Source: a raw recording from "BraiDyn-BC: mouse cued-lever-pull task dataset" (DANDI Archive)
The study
The collection pairs wide-field calcium imaging of mouse cortex with behavioural measurements over 15 sessions of learning to pull a lever for water after a tone. The same mice were also imaged at rest and during sensory stimulation under anaesthesia.

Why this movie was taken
It is one resting recording of many, not chosen for its content, made before the first training day. Head-fixed awake female VG1-GC#119 (VGluT1-Cre::Ai162, 152 days) has GCaMP6s in excitatory neurons, imaged through intact skull; signals are population activity, not single cells. No tones or rewards; lever free. Olfactory bulbs top, visual cortex bottom, left hemisphere left. Left panel: blue-excited fluorescence, fixed contrast. Right: blue minus violet dF/F (reduces blood-flow signals; some remain on vessels), relative to each pixel's 25th percentile in the clip, black -6.2% to white +27.8%. Each of 199 frames averages 9 raw frames (about 0.3 s), 0-59.4 s; faster events are blurred. Scale not recorded. Lever pulls: many from 17.9-28.5 s, then 34.4-34.8, 37.9, 41.2-45.3, 46.4, 57.2, 58.5 and 59.1-59.4 s. Licks: near 12.1, 17.2, 34.5, 41.3 and 57.0 s. Load-sensor body movement is highest about 18-30 and 42-48 s.

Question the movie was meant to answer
How does activity across dorsal cortex vary over time and place at rest, and does it relate to spontaneous movement?

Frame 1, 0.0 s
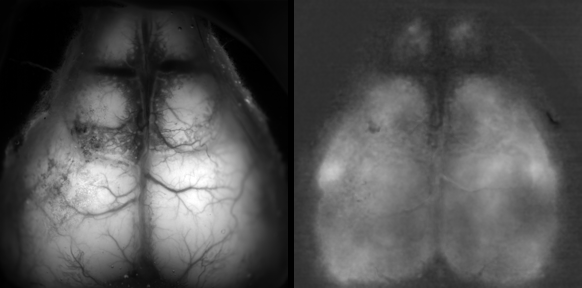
This is the dorsal cortex of an awake mouse, seen through intact skull: olfactory bulbs in front, then frontal and motor areas, somatosensory cortex laterally, retrosplenial cortex along the midline and visual cortex behind. VGluT1-expressing excitatory neurons carry GCaMP6s, which brightens as spiking raises their calcium, so each pixel sums many cell bodies and much neuropil. Because GCaMP6s decays slowly, brief bursts leave a lingering trace. Thalamic input, long-range and callosal connections and neuromodulators such as acetylcholine and noradrenaline normally coordinate these areas, and in other awake mice, movement and arousal account for much of their activity. With no tones or rewards, the recording asks how much of this variation follows self-generated movement.

The clip opens with the cortex already broadly active on both sides: somatosensory cortex is about 12-14% above its low reference, frontolateral and visual cortex about 10%, and medial frontal and retrosplenial cortex about 6%. The strongest activity is a pair of lateral foci midway along the hemispheres, sharper on the left, probably in lateral somatosensory cortex, though nearby auditory cortex is possible. The bulbs are only slightly raised. No pull or lick is logged, but the log starts with the clip, so a movement just before it cannot be excluded. A brief dark mark at the skull edge and a thin bright line along a right-hemisphere vein suggest that tissue was moving, though residual blood signal could also mark the vein.

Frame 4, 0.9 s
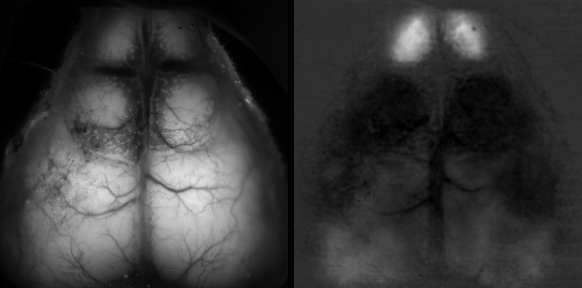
The cortex and olfactory bulbs move in opposite directions: the excitatory network across the dorsal cortex falls quiet while both bulbs switch on strongly. Frontal and motor cortex lose signal first, dropping below their low reference level by 0.9 s. The lateral foci fade next, and visual cortex keeps a weak residue. Both hemispheres fall together, which suggests a shared withdrawal of drive, perhaps the end of a brief aroused or active bout that began before the clip. Slow GCaMP6s decay means that firing probably dropped before the calcium signal did.

The bulbs rise mostly within 0.6 s and then hold. Their VGluT1 cells include mitral and some tufted cells, so a bout of sniffing or an odour is a likely driver, though respiration is not reported. No pull or lick accompanies either change. Vessels now stand out dark, so changing blood volume or oxygenation may contribute to the cortical drop, but the opposite bulb response argues against a uniform optical artefact.

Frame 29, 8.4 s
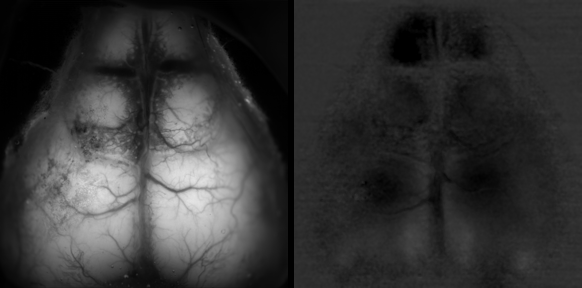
The cortex passes through a deep trough and then settles into a quiet state in which areas take turns being weakly active. Frontal, motor and somatosensory cortex bottom out near 1.5 s, and by 2.1-2.4 s visual cortex is also below its low reference. Both bulbs hold until 2.1 s and are back near reference by 2.7 s, fast enough to suggest that mitral and tufted firing stopped abruptly, perhaps as sniffing ended.

Retrosplenial cortex rises on both sides from 3.0 s, gives way at 3.9 s to brief paired medial activity, probably limb or trunk somatosensory cortex, and peaks near 4.8 s at about 6-7%, while visual cortex stays low. Its strips flank the dark midline sinus, which favours neural activity over blood signal. A faint frontal-to-lateral band, clearer on the right, follows at 6.0-6.3 s.

At 7.8 s a symmetrical arc switches on from frontolateral motor cortex to lateral, probably orofacial, somatosensory cortex: its frontal end climbs from about 4.5% below reference to nearly 2% above it within 0.3 s, then fades by 8.4 s. That speed and symmetry favour a neural event. By 8.4 s the bulbs are well below reference, more so on the left, and paired low foci mark probable trunk or parietal cortex. With no pulls or licks logged and almost no body movement, these shifts look internally driven, though unrecorded facial movement remains possible.

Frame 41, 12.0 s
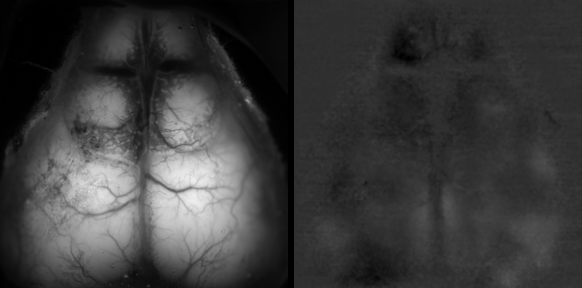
The resting cortex keeps swinging between near-reference activity and brief, widespread quieting, so the earlier idea that it had settled after one trough was premature. Retrosplenial cortex rises on both sides at 8.7 s and stays raised at 9.0 s while frontal, motor, somatosensory and visual cortex drop together. This opposition favours a shift between networks over a uniform loss of drive, although residual blood signal may deepen the trough. Most areas partly rebound by 9.6 s and dip again at 9.9 s, when the retrosplenial strips also fade. Paired frontolateral patches, probably motor cortex, rise weakly at 10.5-10.8 s, and the strips return by 11.1 s ahead of another dip at 11.4 s.

The bulbs follow their own course: they partly recover, with weak anterior activity at 9.6-9.9 s, and fall well below reference again by 10.8 s. Changing breathing or sniffing is a possible driver.

By 12.0 s the hemispheres differ more, with weak right lateral and posterior patches while left visual cortex stays low. A lick is logged near 12.1 s, but the right lateral patch was already faintly present at 11.4 s, so licking alone cannot explain it. Unrecorded whisking or facial movement could.

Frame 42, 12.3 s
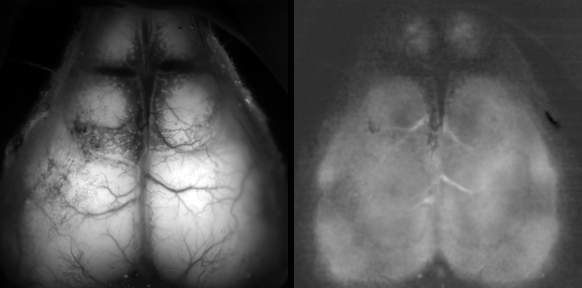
Excitatory networks across nearly the whole dorsal cortex now switch on together, the largest and fastest change so far. Within one 0.3 s step, frontal, motor, somatosensory, retrosplenial and visual cortex rise from near reference to roughly 8-15% above it on both sides, while the bulbs only move from just below reference to about 4% above it. Paired lateral foci stand out from their surroundings, while a medial frontal patch on each side, probably secondary motor cortex, lags behind.

The lick near 12.1 s coincides with this step. In other awake mice, cholinergic and noradrenergic axons carry a signal of whisker movement, walking and arousal that is shared across the dorsal cortex (PMC10238096), so a shared arousal or movement signal carried by such neuromodulators and thalamus is the likely cause. Lick and onset cannot be ordered at this resolution, so licking may accompany the activation and not drive it. No pull is logged.

Large veins also brighten, too quickly for a typical blood-flow response, so slight brain movement or imperfect correction may add to the rise. The dark mark seen at the skull edge at the start of the clip also returns, so that opening activation may have been the same kind of event, following movement before recording began.

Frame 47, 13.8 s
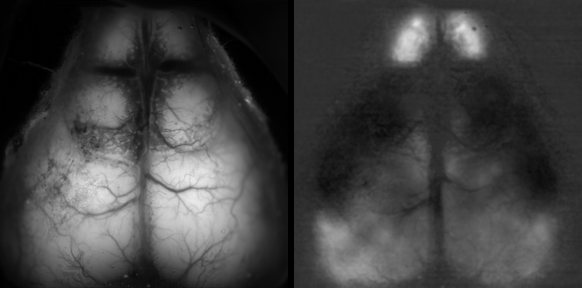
The cortex-wide activation peaks at 12.6 s, or 12.9 s in some posterior areas, and then collapses from front to back, while both olfactory bulbs keep rising to a strong, held response. Frontolateral motor and lateral somatosensory cortex lose signal from 12.9 s and lie 2-3% below reference by 13.8 s, with medial frontal cortex back at reference. Medial parietal or trunk cortex fades more slowly, and posterolateral cortex, probably lateral visual areas with possible auditory cortex, stays most active, about 8-12%, especially on the left.

This repeats the sequence at 0.9 s: bulbs on, anterior cortex off, a posterior residue. Both episodes fit a brief arousal or orofacial event with continued sniffing, though breathing is not reported. The regional difference suggests longer drive to posterior areas, not GCaMP6s decay alone. Darkening veins and midline sinus suggest that residual blood signal may deepen the undershoot.

The vein brightening at 12.3 s vanished as cortex rose further, so brief brain movement probably explains the vessels but not the activation. No new lick or pull is logged.

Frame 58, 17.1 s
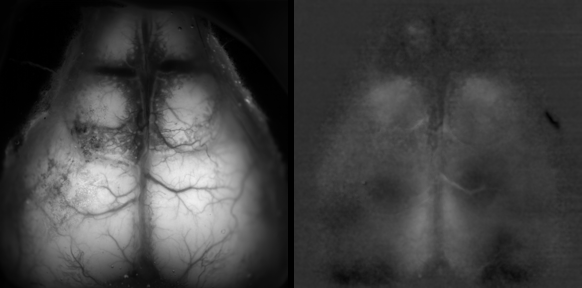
The cortex completes its trough and then re-engages piece by piece. By 14.4 s somatosensory cortex is about 5% below reference, ending at a sharp border with still-active posterior cortex, while frontal and motor areas are 2-3% below and the bulbs are already fading. The anterior trough largely lifts by 15.0 s, faster than a typical blood-flow change, so neural recovery probably dominates, although paired low foci persist in trunk or parietal cortex. Visual cortex, the last to fade, then undershoots on both sides.

Next, paired frontolateral bands, probably motor cortex with lateral somatosensory cortex, switch on at 15.9 s and fade by 16.5 s, when left posterior cortex is briefly active and right visual cortex stays low. The bands return more strongly at 16.8 s, at about 5%, and at 17.1 s retrosplenial cortex joins them. This weakens the earlier idea that retrosplenial activity simply opposes frontal activity.

A lick is logged near 17.2 s and pulls start at 17.9 s. The second frontolateral pulse begins before both, so it could be movement preparation or small unlogged facial movement; but the first pulse passed without either, so the pattern does not by itself predict action. Brightened veins, as at 12.3 s, suggest slight brain movement, but do not explain the separate frontal patches.

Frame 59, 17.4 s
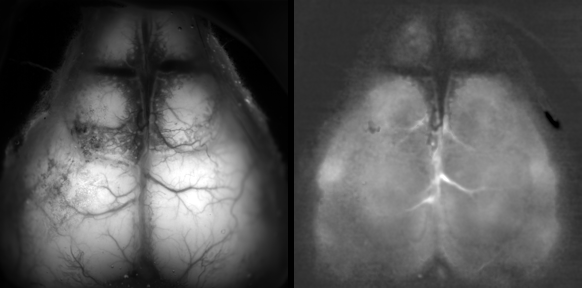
Excitatory networks across nearly the whole dorsal cortex switch on together again, as at 12.3 s. Within one 0.3 s step, frontal, motor and somatosensory areas rise to 10-15% above reference on both sides, the low parietal or trunk foci fill in, and both bulbs become weakly active. The paired lateral foci stand out again, which fits orofacial or forelimb somatosensory input, though their exact area is uncertain. Medial frontal cortex again lags, and visual cortex rises less. The frontolateral bands and retrosplenial strips, the only clear activity a moment ago, are now nearly lost in the general rise.

The lick near 17.2 s comes at the start of this rise, and the first logged pull only at 17.9 s. The activation therefore cannot be feedback from pulling; licking, a shared arousal signal, movement preparation or unlogged body movement is more likely. This second pairing with a lick strengthens the link, but does not show cause.

The midline sinus and large veins brighten sharply and the skull-edge mark returns, so brain movement or imperfect blood correction probably inflates the signal, but does not explain the paired lateral foci.

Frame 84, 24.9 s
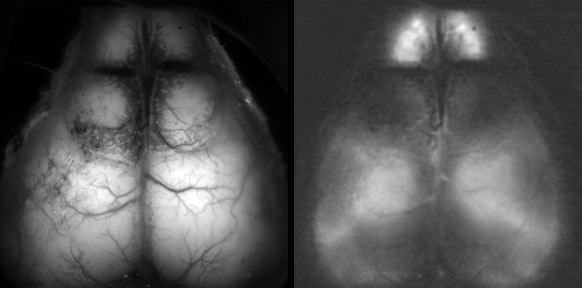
The cortex now enters a sustained movement state: instead of collapsing within about two seconds, as after 12.3 s, posterior activity persists while the mouse pulls repeatedly and body movement is high. Paired medial foci, probably limb and trunk somatosensory cortex extending into parietal cortex, already reach about 22% at 17.7 s and peak near 26% at 18.0-18.3 s, with strong posterolateral cortex. They have largely risen by the first logged pull at 17.9 s, so reaching or postural movement, with its touch and proprioceptive feedback, probably drives them as much as the lever does, aided by arousal. Visual cortex then fades, leaving an oblique band from the foci toward lateral visual or auditory areas. The foci settle to about 17-18% by 24.9 s despite continued pulling, consistent with adaptation or less vigorous limb movement.

Lateral frontal and motor cortex instead falls back from about 13% to 2-3% by 18.6 s and stays within 0-2% of reference; a medial frontal strip is slightly higher, about 5%. Low signal need not mean motor output is silent: sparse firing could be averaged out, and residual blood signal could mask activity.

Both bulbs climb to near the display maximum by 19.8 s and remain high, probably through continued sniffing.

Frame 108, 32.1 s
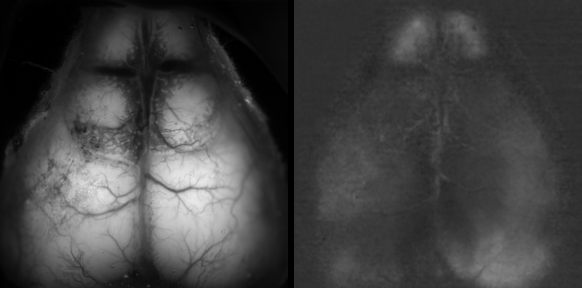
The cortex leaves its movement state in steps that follow body movement more closely than the lever. The paired foci hold level at about 17-18% until the last pull at 28.5 s, so their earlier decline looks like the settling of an onset peak and not progressive adaptation. From 28.8 s the left focus strengthens to about 21% while the right falls to 14%; a one-sided limb movement, mainly on the right, could do this, but limbs are not reported. Both foci then fade from about 30 s, when body movement drops, and by 32.1 s they are within 2-3% of reference, consistent with loss of limb and trunk feedback.

Both bulbs stay near maximum through 29.7 s, then halve by 30.3 s. They outlast pulling by about a second but end with body movement, so sniffing or arousal tied to that movement probably drives them more than the lever action.

Visual cortex switches on abruptly as this happens: from 7-9% at 29.4 s it peaks at 30.0 s at about 16% on the left and 21% on the right. By 32.1 s it remains active mainly on the right. It may be released from movement-related suppression, or receive new visual input. The uncorrected fluorescence rises as steeply, so blood-volume recovery is a poor explanation. Weak lateral activity also persists, probably somatosensory.

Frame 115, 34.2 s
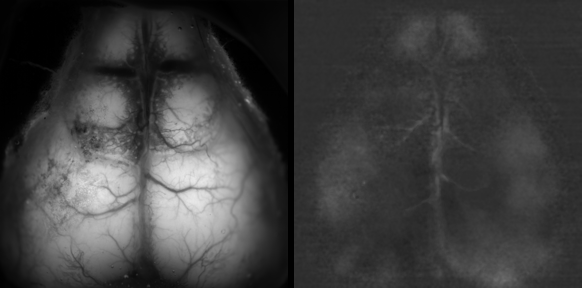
The cortex drifts into a quiet state between movement bouts, with weak lateral activity outlasting the rest. Right visual cortex fades gradually, most of its loss coming by 33.6 s, while left visual cortex dips lowest near 32.7 s and then partly recovers, so the hemispheres become more alike. This slow fade fits waning drive plus GCaMP6s decay, and shows that the one-sided visual activity was transient. Both bulbs also decline steadily but stay above reference, probably as sniffing eases.

Paired lateral areas, probably somatosensory, stay weakly active and soften slightly by 34.2 s. Small whisker or facial movements could sustain them without pulling, but neither was recorded. Frontal and medial cortex remain near or below reference, with retrosplenial cortex lowest around 33.6-33.9 s.

A pull and lick follow at about 34.4-34.5 s, yet no broad activation precedes them by 34.2 s. Slightly brighter medial veins suggest residual blood signal or slight brain movement, not a cortical rise.

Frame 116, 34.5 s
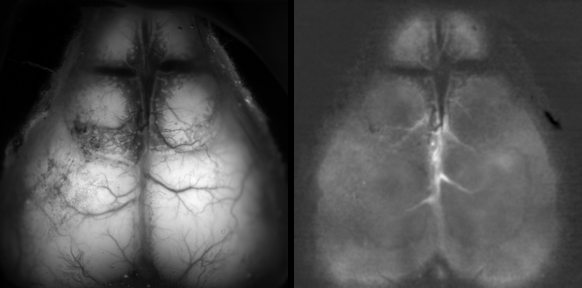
Excitatory networks across both hemispheres switch on together for a third time, now with a pull (34.4-34.8 s) and a lick (near 34.5 s). Within one 0.3 s step, somatosensory, visual and, more weakly, frontal and motor areas rise from near reference to several percent above it, and the bulbs strengthen. Left visual cortex catches up with the right, which suggests a shared arousal or movement-related drive to both sides. A right lateral focus, probably somatosensory cortex, stands out slightly, but its cause is unclear.

All three sudden activations now fall near a lick, which strengthens that association. Pull and lick overlap here, so neither can be singled out, and order is unresolved. The medial limb and trunk foci of the long pulling bout remain relatively weak, as does medial frontal cortex, so this is a general onset and not yet that movement state.

The midline sinus and its veins brighten most, so brain movement or imperfect blood correction probably inflates the rise.

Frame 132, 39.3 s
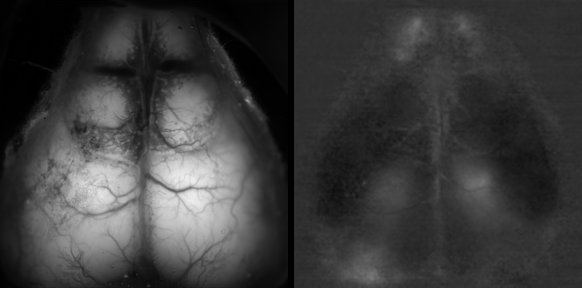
Two short movement-linked episodes run through a similar cortical sequence, and the second (pull at 37.9 s, no lick logged) shows that it does not need a recorded lick. After the first pull and lick, cortex peaks near 34.8 s; by 35.4 s both bulbs, the paired medial limb or trunk foci and posterolateral cortex remain strongly active, while medial posterior cortex is low. Frontal and lateral cortex fall to reference by 36.0 s; visual cortex fades more slowly, and the bulbs hold through 36.6 s before falling. As the anterior trough lifts, paired frontolateral patches, probably motor cortex, rise to about 3% at 36.6 s and again at 37.2-37.5 s.

At 37.8 s a weak activation spreads over somatosensory, retrosplenial and visual cortex on both sides, continuing to 38.1 s, while the frontolateral patches do not gain. It resembles the lick-linked onsets but is less than half as large, and the veins brighten again, probably from brain movement. Bulbs follow by 38.4 s. By 39.3 s frontal and lateral somatosensory cortex are 1-3% below reference, leaving left visual activity and a compact right focus, stronger than its left partner. Lingering input from the left limb or trunk may explain that asymmetry. Brief movement thus gives brief activation, unlike the long pulling bout, though residual blood signal may deepen the trough.

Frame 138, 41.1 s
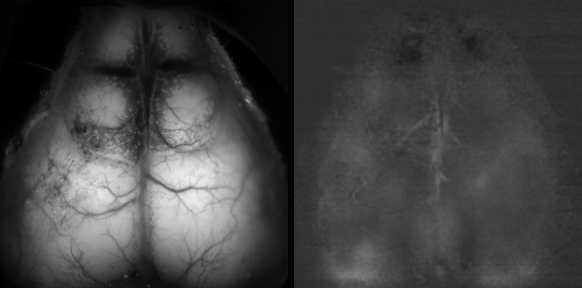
The cortex recovers from its trough in the order seen after the 12.3 s event: the frontal trough lifts by 39.6 s, then paired frontolateral patches, probably motor cortex, rise to about 3% at 39.9-40.2 s and fade by 40.5 s. This repeat suggests rebound as the network re-engages, although a motor plan or small unlogged movement could also drive the patches; no pull or lick is logged here. At 40.5 s activity shifts medially and backward, with weak retrosplenial cortex and both limb or trunk foci at 2-4%.

The bulbs, still active at 39.6 s, fall to or below reference by 39.9 s, are lowest at 40.5 s and then partly recover, probably as sniffing stops and ordinary breathing resumes. The compact right focus persists weakly, consistent with declining limb or trunk input and GCaMP6s decay. Left visual cortex stays active throughout and strengthens to about 6%, so its drive does not simply follow movement.

By 41.1 s lateral cortex rises weakly on both sides and right posterior visual cortex joins the left. A pull at 41.2 s and lick near 41.3 s are close enough that order is unresolved, and brightening midline veins suggest slight brain movement.

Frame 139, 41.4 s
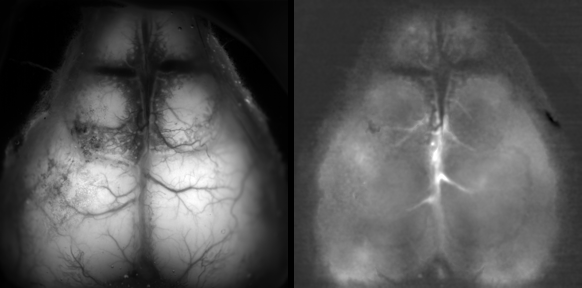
Excitatory networks across both hemispheres switch on together again, this time with a pull at 41.2 s and a lick near 41.3 s. Within one 0.3 s step, most of the cortex goes from 2-4% to 8-12% above reference, and both bulbs go from about reference to active. Lateral cortex, probably orofacial or forelimb somatosensory, rises most, with a clear left focus. Medial frontal and retrosplenial cortex rise less. The compact right focus now barely stands out, so limb and trunk input has not yet dominated as it did during long pulling.

Left visual cortex was already active and gains about 7%, as much as the right, so it stays the stronger side. That suggests a shared arousal or movement signal added to its own ongoing drive. Pull and lick coincide, so their contributions cannot be separated.

The midline sinus and joining veins brighten far more than cortex, so brain movement or imperfect blood correction probably inflates the rise, especially medially.

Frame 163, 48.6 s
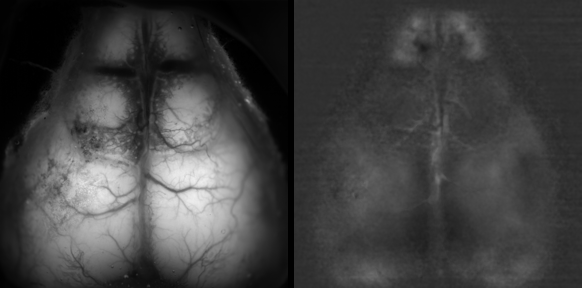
The cortex enters its movement state a second time and holds it for about as long as the body moves. By 42.6 s the paired medial foci, probably limb and trunk somatosensory cortex, dominate with the posterolateral areas and strongly active bulbs; the left focus is stronger, peaking near 22% at 42.9 s. A compact left far-lateral focus, probably orofacial or secondary somatosensory cortex, stands out at 42.3-42.9 s and has merged into its surroundings by 43.8 s, which suggests a brief input. Frontolateral cortex settles to 2-3% by 43.8 s, and visual cortex fades more slowly through 46.2 s, repeating the first bout's order. With the 46.4 s pull, right visual cortex briefly doubles, from about 4% to 8%.

The foci stay active across the pause in pulls (45.3-46.4 s) and, declining slowly, are still at 13% at 47.4 s, a second after the last pull. Continuing body movement, with its touch and proprioceptive feedback, therefore explains them better than lever action, although GCaMP6s decay adds some lag. By 48.6 s, as movement eases, foci and bulbs have dropped steeply together, probably through loss of feedback, arousal and sniffing. Medial posterior cortex is lowest, and visual cortex shows only a faint posterior residue, not the clear rise that followed the first bout.

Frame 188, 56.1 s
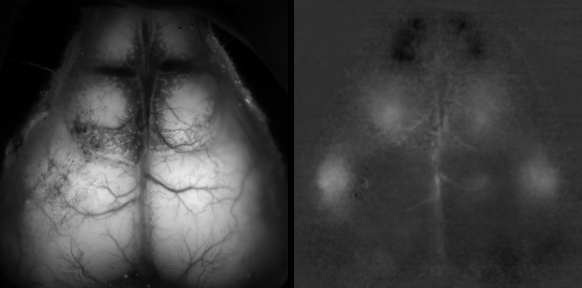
The cortex leaves its movement state and engages a different network, in pulses: a strong, nearly symmetrical arc from frontolateral motor cortex into lateral, probably orofacial, somatosensory cortex. First a weak two-sided activation at 49.5-50.1 s, strongest in the right medial focus, brings back the bulbs; veins brighten, so a small unlogged movement is likely. Paired frontolateral patches appear by 50.7 s and bulbs drop below reference by 51.6 s. The arc then fires twice, reaching about 11% at its frontal end at 53.7 s, halving by 54.3 s, and reaching 16% at 54.9 s. Retrosplenial cortex rises weakly as it fades at 55.2 s. By 55.8 s the arc is gone and far-lateral foci (perhaps secondary somatosensory or auditory cortex) appear; at 56.1 s they peak together with more medial frontal foci, a new combination and not a remnant of the arc.

No pull or lick is logged and body movement is low, so small jaw or whisker movements, or internally generated activity in linked motor and sensory areas, are the likely drivers. It resembles the brief arc at 7.8 s, which followed no movement bout, so rebound alone explains it poorly. Uncorrected fluorescence shows the same pulses, so blood signal does not make them. Visual cortex and bulbs stay quiet, nearly the reverse of the pulling bouts. The compact right focus persists weakly, independent of the arc.

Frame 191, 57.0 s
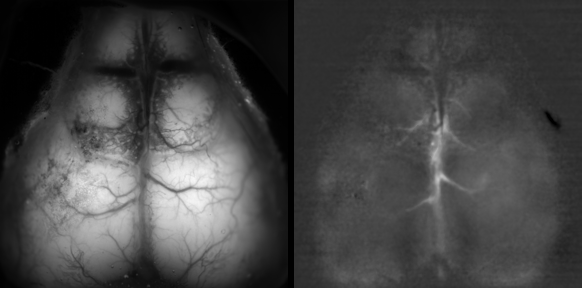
The linked motor and sensory network shuts down, and within one 0.3 s step excitatory populations across both hemispheres switch on together. The paired frontal and far-lateral foci weaken in parallel by 56.4 s and are gone by 56.7 s, when frontal and lateral cortex dip slightly below reference. This shared, rapid loss supports a common or coupled drive, and with slow GCaMP6s decay, firing probably fell earlier.

At 57.0 s lateral, somatosensory and posterior cortex rise about 4-6%, most on the right, frontal cortex slightly less, and the bulbs go from about 1% below reference to slightly above it, probably as sniffing begins. Medial posterior cortex lags. All five logged licks now coincide with a broad onset, favouring a shared orofacial or arousal signal, but the weaker onset with the 37.9 s pull shows that a lick is not required, and lick and the pull at 57.2 s are too close to order. Sharply brightened midline veins suggest brain movement or imperfect blood correction inflates this modest rise.

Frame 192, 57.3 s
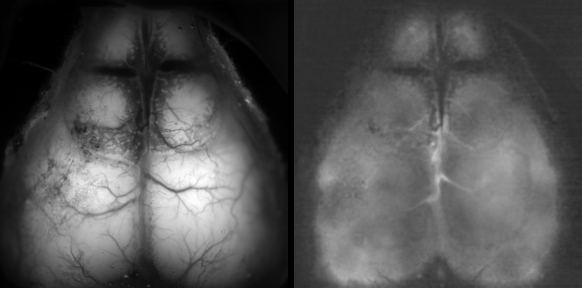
The excitatory networks complete the activation that was only beginning at 57.0 s. Both olfactory bulbs become clearly active, and frontal, lateral somatosensory and posterolateral cortex climb to 7-13% above reference on both sides. Left posterior cortex, including visual areas, gains most, about 9%. Far-lateral foci stand out on each side, probably orofacial or secondary somatosensory cortex, together with a broad right lateral area. Medial frontal and retrosplenial cortex rise much less, and the paired limb and trunk foci of the pulling bouts do not yet dominate.

The lick near 57.0 s and pull at 57.2 s straddle this rise, which fits orofacial input added to shared arousal drive, with sniffing probably recruiting the bulbs. Limb feedback may arrive later, but the order stays unresolved.

The midline sinus gains only about 2% here, less than the cortex around it, so brain movement explains little of this second step, and neural activity is the better explanation.

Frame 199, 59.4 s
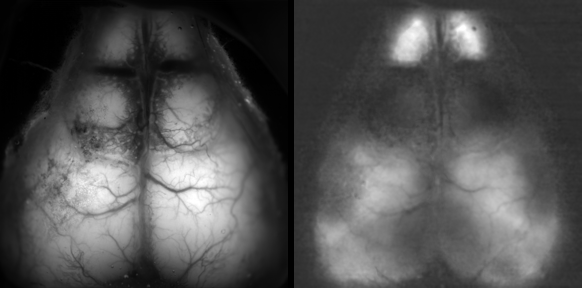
The cortex enters its movement state for a third time, reaching it within about a second of the lick and pull. By 57.9 s the paired medial foci, probably limb and trunk somatosensory cortex, emerge with posterolateral cortex, while frontolateral cortex loses its brief rise and falls to reference by 58.2 s, slightly below it on the right. The foci follow the 57.2 s pull, which fits the limb feedback anticipated earlier, although arousal could contribute. They peak near 20% around the 58.5 s pull and persist through the next (59.1-59.4 s), while posterolateral and visual cortex ease on both sides after 58.8 s. Medial posterior cortex stays relatively low.

Both bulbs climb throughout, probably through continued sniffing. Midline veins brighten briefly with the 58.5 s pull, when the foci gain about 4%; brain movement may inflate that step, but the foci were already strong before it and outlast it.

Across this clip, movement repeatedly accompanies this posterior and bulb pattern, whereas the frontolateral arc and one-sided visual activity without logged pulls or licks show that other dynamics also shape the resting cortex.

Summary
In this awake mouse, GCaMP6s reports the pooled calcium of excitatory neurons, so activity shared across areas through thalamic, cortical and neuromodulatory input appears as changing maps. The clip opens in a broad activation that collapses as both olfactory bulbs switch on (0.9 s). Weak, shifting activity and brief troughs followed until 12 s. Abrupt activation of both hemispheres began at 12.3, 17.4, 34.5, 41.4 and 57.0 s, each close to a lick, with a weaker one at 37.8 s with a pull but no lick. The 12.3 s event collapsed within about two seconds from front to back, leaving bulbs and posterolateral cortex active (13.8 s).

Longer movement bouts (about 18-30 and 42-48 s, and again from 57.9 s) held a different state: active bulbs, paired medial foci (probably limb and trunk somatosensory cortex) and posterolateral cortex, with frontolateral cortex back near reference. As the first bout ended, visual cortex switched on abruptly (30.0 s). When the body was nearly still, a frontolateral-to-lateral arc appeared briefly at 7.8 s, with related frontolateral bands at 15.9 and 16.8 s, and fired strongly at 53.7 and 54.9 s.

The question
The movie answers it partly. Resting activity varies in time and place, moving between cortex-wide onsets (12.3, 41.4 s), anterior troughs (13.8 s), quiet periods (34.2 s) and regional patterns. Much of it follows movement: over 2 s intervals the medial foci (rank correlation 0.92) and bulbs (0.86) track the load sensor closely, frontolateral cortex weakly (0.40). All five licks fall at broad onsets, and in a task recording of the same mouse 10 of 11 lick bouts did too. But a resting recording of another mouse with no licks or pulls shows equally abrupt onsets, so licking is not required. Movement is not the whole account, because the arc appeared without pulls, licks or much body movement. Cause and order remain unresolved: frames are 0.3 s, face and breathing are unreported, vein signals contaminate several onsets, and this is mainly one mouse.

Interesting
1. The bulbs rise more slowly than cortex at onsets, then stay strongly active while frontolateral cortex falls back (0.9, 13.8, 59.4 s), and they end with body movement, not with pulling (30.3 s). This is a dissociation more than an opposition, since both rise at onsets. Sniffing is the likely driver of the bulbs: in other mice their output neurons follow the sniff rhythm even without odour (PMC7378796). Record respiration and pupil size, and repeat with a calcium-insensitive fluorophore.

2. The nearly symmetrical frontolateral arc suggests coupled orofacial motor and sensory areas, driven by small facial movements or internally. I am fairly sure the pattern is neural, because the uncorrected signal shows the same pulses, but unsure of its driver. In other mice, whisking-related activity in whisker sensory cortex depends on thalamus and secondary somatosensory cortex more than on motor cortex (PMC10860602), so motor-to-sensory drive should not be assumed. Facial video, with whisker-pad and jaw EMG, and silencing each end would test this.

3. Visual cortex jumps as a movement bout ends (30.0 s) and becomes one-sided (right at 32.1 s, left around 39-41 s). Unequal visual input, eye movement, release from movement-related suppression or local spontaneous activity could explain it. The asymmetry is visible, but its meaning is a guess. Eye tracking and recording in darkness would test it.

